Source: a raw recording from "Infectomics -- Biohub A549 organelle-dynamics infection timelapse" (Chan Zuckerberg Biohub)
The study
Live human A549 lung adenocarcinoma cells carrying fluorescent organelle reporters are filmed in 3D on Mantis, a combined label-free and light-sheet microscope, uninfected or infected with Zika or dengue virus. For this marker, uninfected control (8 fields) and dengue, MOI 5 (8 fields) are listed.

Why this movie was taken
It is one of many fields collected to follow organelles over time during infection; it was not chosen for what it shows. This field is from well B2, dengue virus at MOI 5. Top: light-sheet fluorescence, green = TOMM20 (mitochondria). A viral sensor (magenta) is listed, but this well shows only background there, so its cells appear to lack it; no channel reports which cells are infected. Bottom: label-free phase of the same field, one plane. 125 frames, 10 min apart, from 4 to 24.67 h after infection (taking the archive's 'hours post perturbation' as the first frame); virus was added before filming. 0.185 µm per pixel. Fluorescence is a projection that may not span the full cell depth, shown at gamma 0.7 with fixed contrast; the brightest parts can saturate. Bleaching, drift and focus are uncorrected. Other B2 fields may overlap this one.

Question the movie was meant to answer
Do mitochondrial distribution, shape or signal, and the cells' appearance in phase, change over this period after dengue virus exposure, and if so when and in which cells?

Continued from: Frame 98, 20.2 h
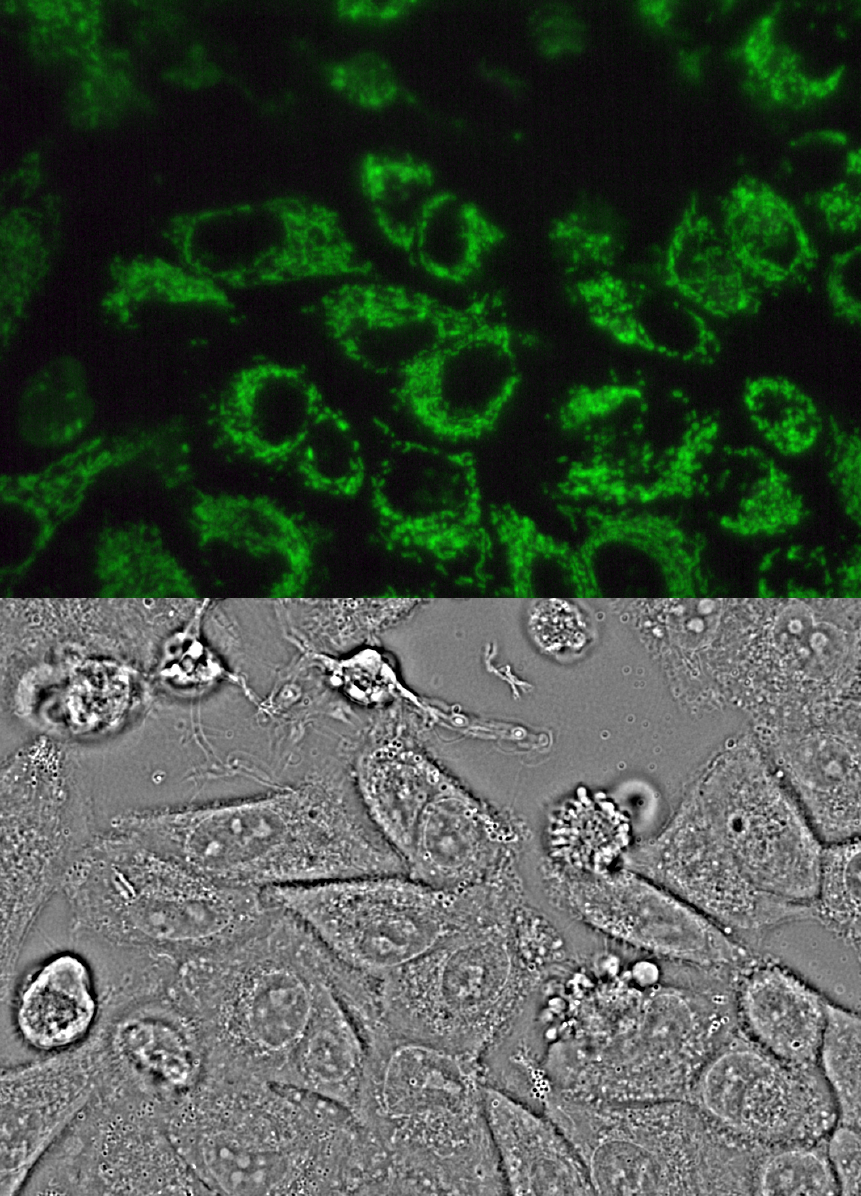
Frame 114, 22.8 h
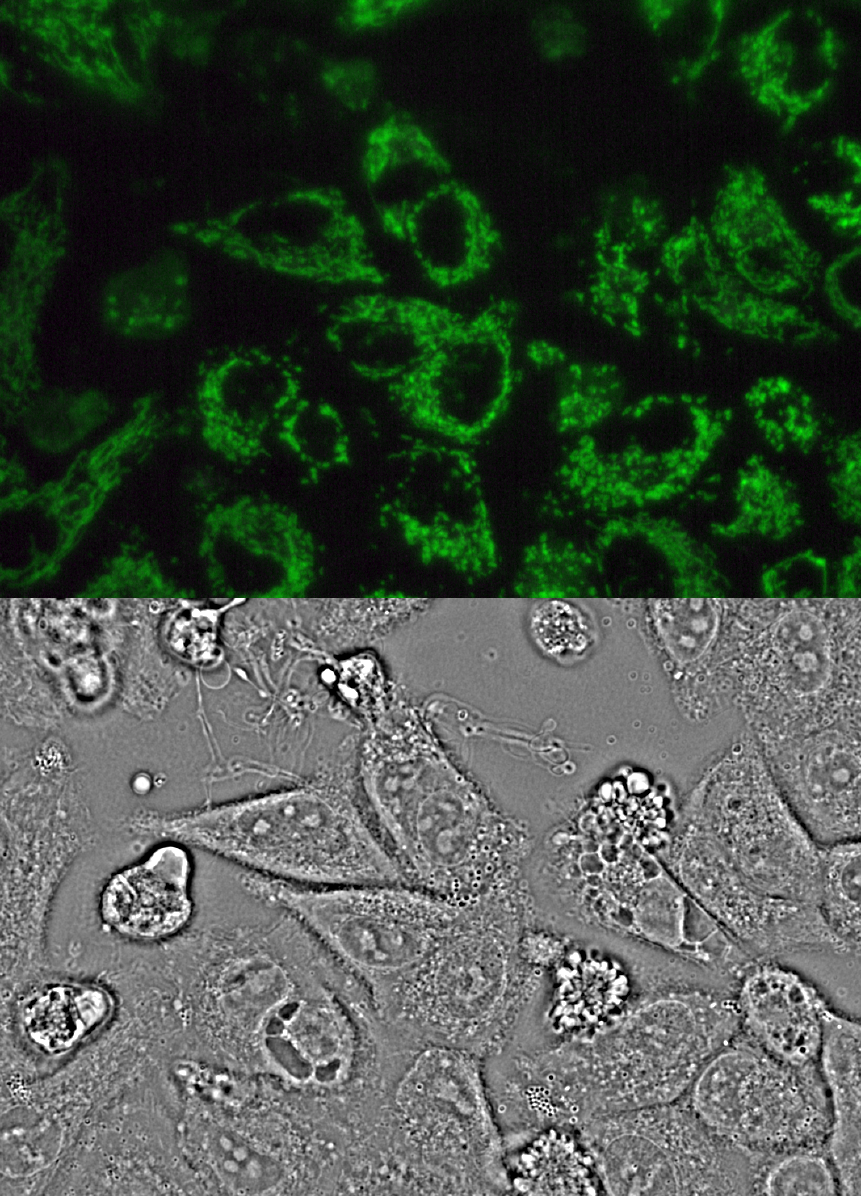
Two kinds of damage now run side by side: abrupt apoptotic collapse and slower swelling of internal compartments. The upper daughter of the 15.5 h division, flat on the left, contracts at 21.5 h and is a blebbed ball by 21.7 h, three hours after its sister. By 22.8 h it has smoothed, with one large blister and mostly diffuse TOMM20, probably as its membrane fails in secondary necrosis. A cell at the lower edge collapses similarly from 21.5 h, and the 20.2 h collapse matures into a dense bleb coat, supporting apoptosis.

Three attached cells build large vacuoles, and all three were born during filming. The smaller daughter of the 17.3 h division and the upper daughter of the 14.5 h division, which lies below the upper blebbing cell, start at about 20.7–21.0 h; the other 14.5 h daughter, the small oval cell at right, follows by 22.2 h. Shared timing in sisters suggests a state inherited from the mother, but three cells are few. These could be swollen ER or endosomes. ER-derived vacuoles are reported in Zika infection (PMC6971992), but dengue's role here is unproven. Mitochondria in the oval cell turn from a ring into separate dots; dots and short rods also mark the other two, but no consistent shortening can be shown there, so fragmentation is at most partial and limited to some cells. Left-hand cells still show long tubules at 22.8 h.

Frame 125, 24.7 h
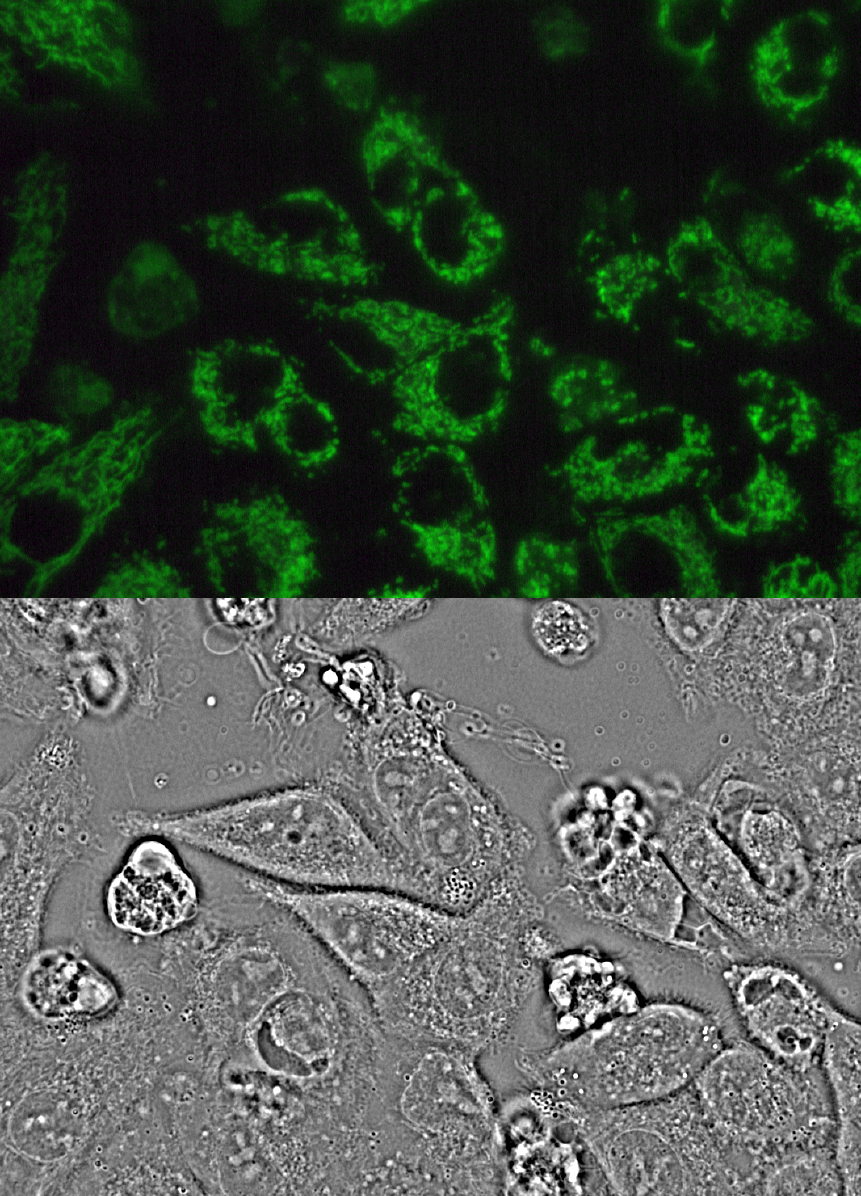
Apoptotic-like collapse takes one more attached cell while the vacuolated cells persist. It is very probably the right-margin cell that blebbed in bouts earlier and then flattened: its dense mitochondrial network can be followed without a break and is still broad at 23.7 h, but by 23.8 h it has contracted and blebbed, reducing its network to a clump. A looser tubular network beside it survives, probably an overlapping neighbour. By 24.7 h the blebs are mostly gone and TOMM20 is dim and hazy, so death is likely, though its stage is unclear. The blebber at right-centre swaps its dense coat for fewer, larger blebs by 23.5–24.0 h, then shrinks, consistent with late apoptosis.

In the smaller central-left cell, separate vacuoles give way to one crescent beside the nucleus, and its mitochondria look somewhat more continuous around the nucleus. Vacuoles also consolidate in the small right-hand cell and diminish below the upper blebber, probably by fusion or emptying. Vacuolation is therefore not simply a step to immediate death. Long tubules persist at left: by 24.7 h damage remains cell-specific, and dengue's role unproven without an infection marker.

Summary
These A549 cells keep their mitochondria as tubular networks gathered around the nucleus, and reshape them as they spread, contract and divide. From 4 to about 14 h, networks shift between rings, crescents and clumps cell by cell, often reversibly. At mitosis (cleavage or daughters at 4.8, 12.2, 14.5, 15.0, 15.5, 17.3 and 18.2 h), mitochondria scatter as short pieces where they can be followed, then regroup within about 30 minutes in most daughters. DRP1-driven fission, known from other cells, probably explains this.

From 14.7 h, ten attached cells collapse one by one (14.7, 15.5, 17.2, 17.3, 18.5, 18.7, 20.2, twice at about 21.5, and 23.8 h). They contract and bleb, and some later grow beaded threads or smooth over, while TOMM20 becomes clumped, then dim or diffuse. Apoptosis, sometimes followed by secondary necrosis, is likely. From about 20.7 h, three other cells, all daughters of divisions seen here, build large vacuoles. Many neighbours keep their networks to 24.7 h.

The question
Mitochondria and phase appearance do change, but only in some cells. Outside mitosis, networks show no shared shift before about 14 h (the 7.2 h blur is focus). Death then appears and accumulates: blebbed and shrunken bodies grow from about 1% of the field before 14 h to 9% at 24.7 h. Another field of this well reaches a similar level and one from a second dengue well about 6%, while three uninfected-control fields end at 1–2%. Clear mitochondrial dots appear with vacuoles in one cell by 22.2 h; elsewhere fragmentation is at most partial. TOMM20 brightness falls to about 63% of its start, against 76–86% in the controls, so bleaching or focus explains only part; dying cells contribute.

The excess death therefore goes with the dengue wells and is not explained by light exposure alone. Whether each dying or vacuolated cell is infected is unanswered, because infected cells are unmarked here, and the controls come from a single well.

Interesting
1. Death strikes cells whose networks still look intact: at 18.5 h before collapse by 18.7 h, 20.0 before 20.2 h, and 23.7 before 23.8 h. Prolonged fragmentation may therefore not be required for death. I am fairly sure of the order at 10-minute resolution. Faster imaging with caspase-3/7 and membrane-potential reporters, with and without caspase inhibitor, would test it.

2. Fate seems to run in families. Both daughters of the 12.2 h division die (14.7 and 17.2 h), as do both from 15.5 h (18.5 and 21.5 h); both from 14.5 h build vacuoles, and so does one from 17.3 h. Daughters of the 4.8, 15.0 and 18.2 h divisions show no such collapse. The lineages are clear but few. Inherited infection or recent-division stress could explain it; lineage tracking with an infection reporter, in infected and control wells, plus ER and endosome markers, would decide.

3. Long blebbing precedes death in two cells. The right-margin cell blebs in bouts from 7.8 h, keeps its nucleus and network, flattens by 19.0 h, and very probably is the one that collapses at 23.8 h. The upper-edge cell is beaded from 12.2 h and collapses by 18.7 h. Recurrent cortical contractility is thus reversible, but may mark vulnerable cells. ROCK or myosin inhibition, with annexin V and a caspase reporter, could test this.

